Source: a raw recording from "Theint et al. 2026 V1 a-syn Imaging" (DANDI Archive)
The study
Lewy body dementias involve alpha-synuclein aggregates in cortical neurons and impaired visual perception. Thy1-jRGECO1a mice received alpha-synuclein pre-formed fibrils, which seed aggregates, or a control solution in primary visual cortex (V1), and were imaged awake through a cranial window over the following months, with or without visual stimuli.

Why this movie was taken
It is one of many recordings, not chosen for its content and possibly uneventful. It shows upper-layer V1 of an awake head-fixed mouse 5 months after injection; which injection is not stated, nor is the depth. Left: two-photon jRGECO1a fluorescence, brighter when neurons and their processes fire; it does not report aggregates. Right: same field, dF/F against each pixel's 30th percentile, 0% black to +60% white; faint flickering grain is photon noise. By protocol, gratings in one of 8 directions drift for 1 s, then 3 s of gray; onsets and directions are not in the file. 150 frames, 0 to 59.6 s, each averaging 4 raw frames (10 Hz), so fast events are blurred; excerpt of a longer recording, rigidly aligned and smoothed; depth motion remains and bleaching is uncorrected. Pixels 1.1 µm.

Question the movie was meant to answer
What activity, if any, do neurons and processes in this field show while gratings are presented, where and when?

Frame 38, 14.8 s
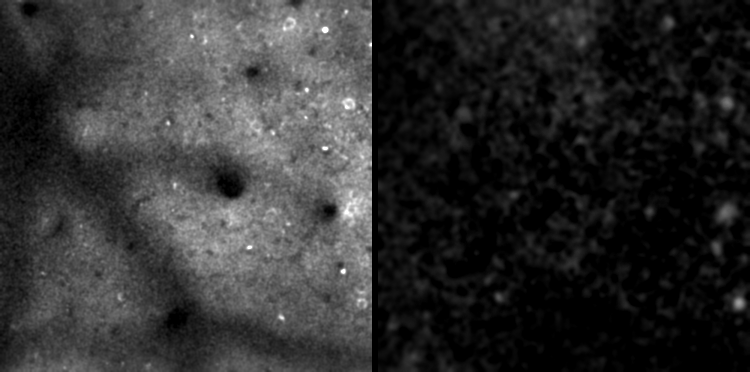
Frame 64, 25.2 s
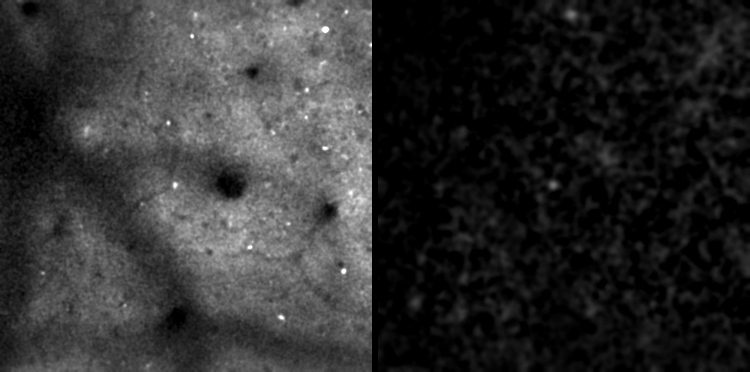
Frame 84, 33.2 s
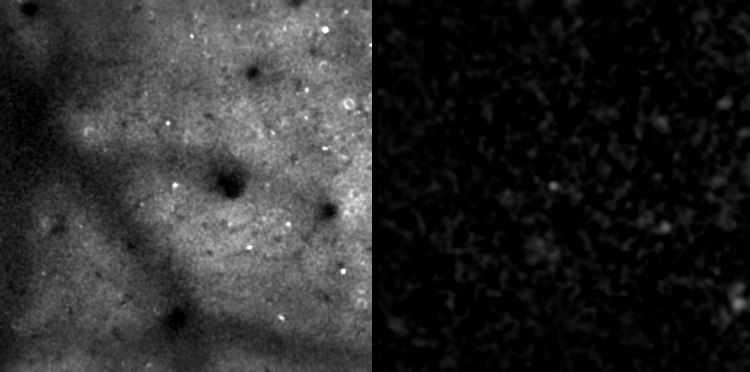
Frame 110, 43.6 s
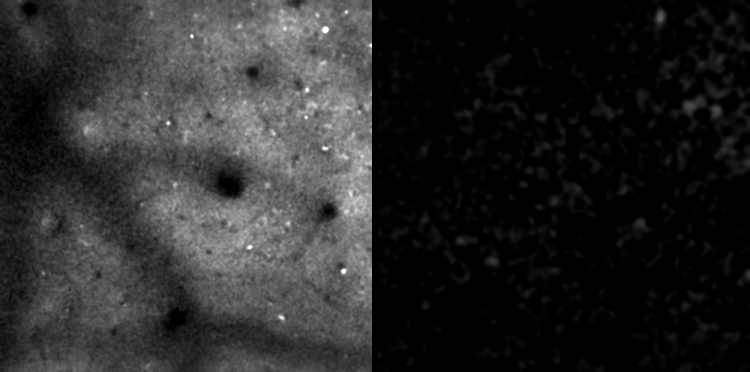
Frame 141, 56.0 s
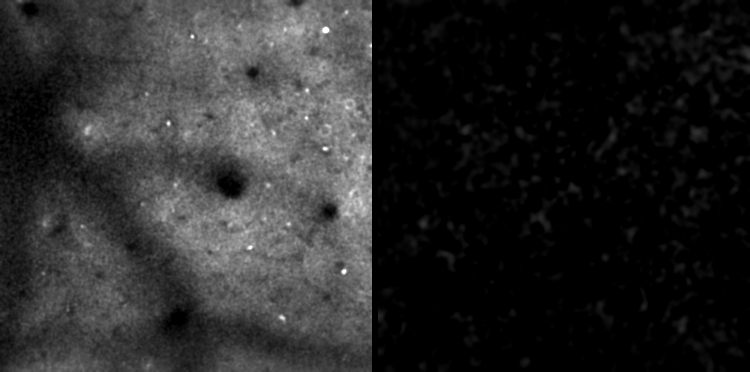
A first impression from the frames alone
Whole-field dips cluster about 1.6 s after burst onset. The notes call the dips unexplained, but their timing looks structured. Seen: the dF/F view is nearly black at 11.6 and 47.6 s. The notes report dips at 31.6 s (part of the field) and 39.6 s. All four fall 1.6 s after a burst onset (10, 30, 38, 46 s), and 35.6 and 43.6 s, at the same phase, are also very dark. The 52.4 s dip is later (2.4 s). Inference: if bursts mark grating onset, this is about 0.6 s after offset. Candidates are post-stimulus withdrawal of input, inhibition, a blink or body movement changing depth, or blood absorption. Recovery within one frame after the deepest dips is fast for blood volume, so movement or an optical cause remains serious.

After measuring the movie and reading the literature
Visual cortex briefly dims after each visual response
In one awake mouse shown gratings, the whole field of visual cortex dimmed below its earlier level about 1.6 seconds after the start of an activity burst in 13 of 14 cycles, while 12 of 12 stable bright dots kept their brightness in the deepest dips, which points to a fall in calcium in fine nerve processes although its cause was not tested.

What could not be tested comes first. There are no grating onsets, pupil or running records, depth stacks or unaveraged frames, so the cause of the dips is inference.

The timing itself is well supported in this one clip. After undoing the display gamma and removing slow drift, the field rises at burst onset (+7.8%), decays in 0.8 s and reaches its minimum (-5.6%) at 1.6 s. It is below the pre-burst level in 13 of 14 cycles, and even and odd cycles independently have their minimum at 1.6 s. The clustering is incomplete: of 14 dips below -5%, 8 fall at 1.6 s and 5 lie outside 1.2-2.0 s. Two frames that the reader counted, 35.6 and 43.6 s, are baseline shown as black.

Did the light or the tissue change? In the ten deepest frames the neuropil falls to 0.906 while the 12 steadiest dots keep 1.022; a simulated 10% gain loss would take them to 0.919 and a slight blur to 0.933; 12 of 12 exceed their own surround. Screen light is excluded because the drop scales with brightness. This argues against gain, light leak and blood as main causes. Against my reading: only 52 of 64 dots of all kinds exceed their surround, and dots scatter more in dips (p=0.011), so some depth motion is likely; one of three vessels looks 2% wider; and the undershoot centred on large peaks is weak (-1.2±1.1%).

I infer a fall in neuropil calcium below its ongoing level (about 0.7), perhaps 0.6 s after grating offset. Withdrawn drive, inhibition and state are not separated. State matters: the same mouse before a black screen shows unlocked dips to -20%. Repetition is modest. At 1.6 s the counts in the four other grating movies are 12, 11, 9 and 9 of 14; two reach p<0.05 and none survives correction.

The raw data were averaged four frames at a time and excerpted. A 4 s cycle is exactly ten averaged frames, so time is resolved only to 0.4 s and the dips are blurred; averaging or excerpting would not create a fall below the pre-burst level. Rigid alignment leaves depth motion.

The source paper could not be opened. The nearest paper read, PMC11002944, already reports visually evoked calcium activation and depression; what is left is the short timing in two-photon neuropil. This is an ordinary case of a known kind, useful mainly as a warning about percentile baselines.

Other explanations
1. Gain, laser or detector change (about 0.03). Predicts equal fractional loss in dots. Against: dots 1.022, control 0.919. Vessel lumen unusable, near the display floor.
2. Screen light leaking into the detector (about 0.01). Additive light would spare background-subtracted dots, so it needs its own test: the drop should be equal in dark and bright areas. It is not: 18.6, 29.2, 38.7 units by brightness tercile, 9.4, 9.3, 8.9%.
3. Blood absorption (about 0.08 as main cause). Published GFP controls dim with gratings. It should dim dots too; they did not. For it: 1 of 3 penetrating vessels looks 2% wider at 1.6 s (1.022±0.007) and anticorrelates with brightness (r=-0.42); the other two give r=-0.16 and +0.15. Thresholded size may itself depend on surround brightness.
4. Depth movement (about 0.15). For: greater dot scatter in dips, p=0.011. Against: mean dot brightness kept, blur control 0.933, no in-plane shift. Blur is only a proxy for depth motion.
5. Arousal, blink (as lost visual input) or quiet cortical states (about 0.2 for the deepest dips). For: unlocked dips on a black screen and 5 of 14 off-phase dips here. Against: 13 of 14 cycles.
6. Averaging or display. The 30th-percentile black explains the dark look of 35.6 and 43.6 s, not the linearised undershoot. The fold alone cannot give a level below the pre-burst frames.

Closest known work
Nearest, PMC11002944 (opened): Thy1-GCaMP6s mouse visual cortex, 10 Hz LED flicker and microstimulation. Same: visually evoked calcium activation and depression below the pre-stimulus level with similar magnitudes, 5 of 5 mice, over almost the whole field. Differs: 10 s flicker, mainly widefield for vision, slower; another indicator; two-photon depression mostly somatic, after microstimulation. One passage says the pattern was not seen with visual stimulation. What is left as new: only the short, 1.6 s timing in two-photon upper-layer neuropil with jRGECO1a and 1 s gratings.
PMC12119086 (opened): GFP control in awake V1; gratings lower GFP by apparent blood occlusion. Differs: here stable dots do not dim.
PMC5519560 (opened): coherent grating-driven neuropil responses in mouse V1. Differs: 0.5-0.6 s gratings; passages read do not report an undershoot.
PMC5883328 (abstract only): arousal changes V1 population voltage; relevant to rival 5.

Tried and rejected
First dot test used dots clipped at the display ceiling; replaced by unclipped pixels with a gain control and, after review, per-dot counts, blur and light-leak tests. Vessel lumen as reference: near the display floor. Fine-structure correlation with the mean: falls in some dips, confounded by photon count. Somata: most of 11 hand-placed cells are slightly low at 1.6 s (0.93-1.00), uncorrected for neuropil, so not evidence of cell suppression. Peak-triggered averages: undershoot in the main movie only -1.2±1.1%.

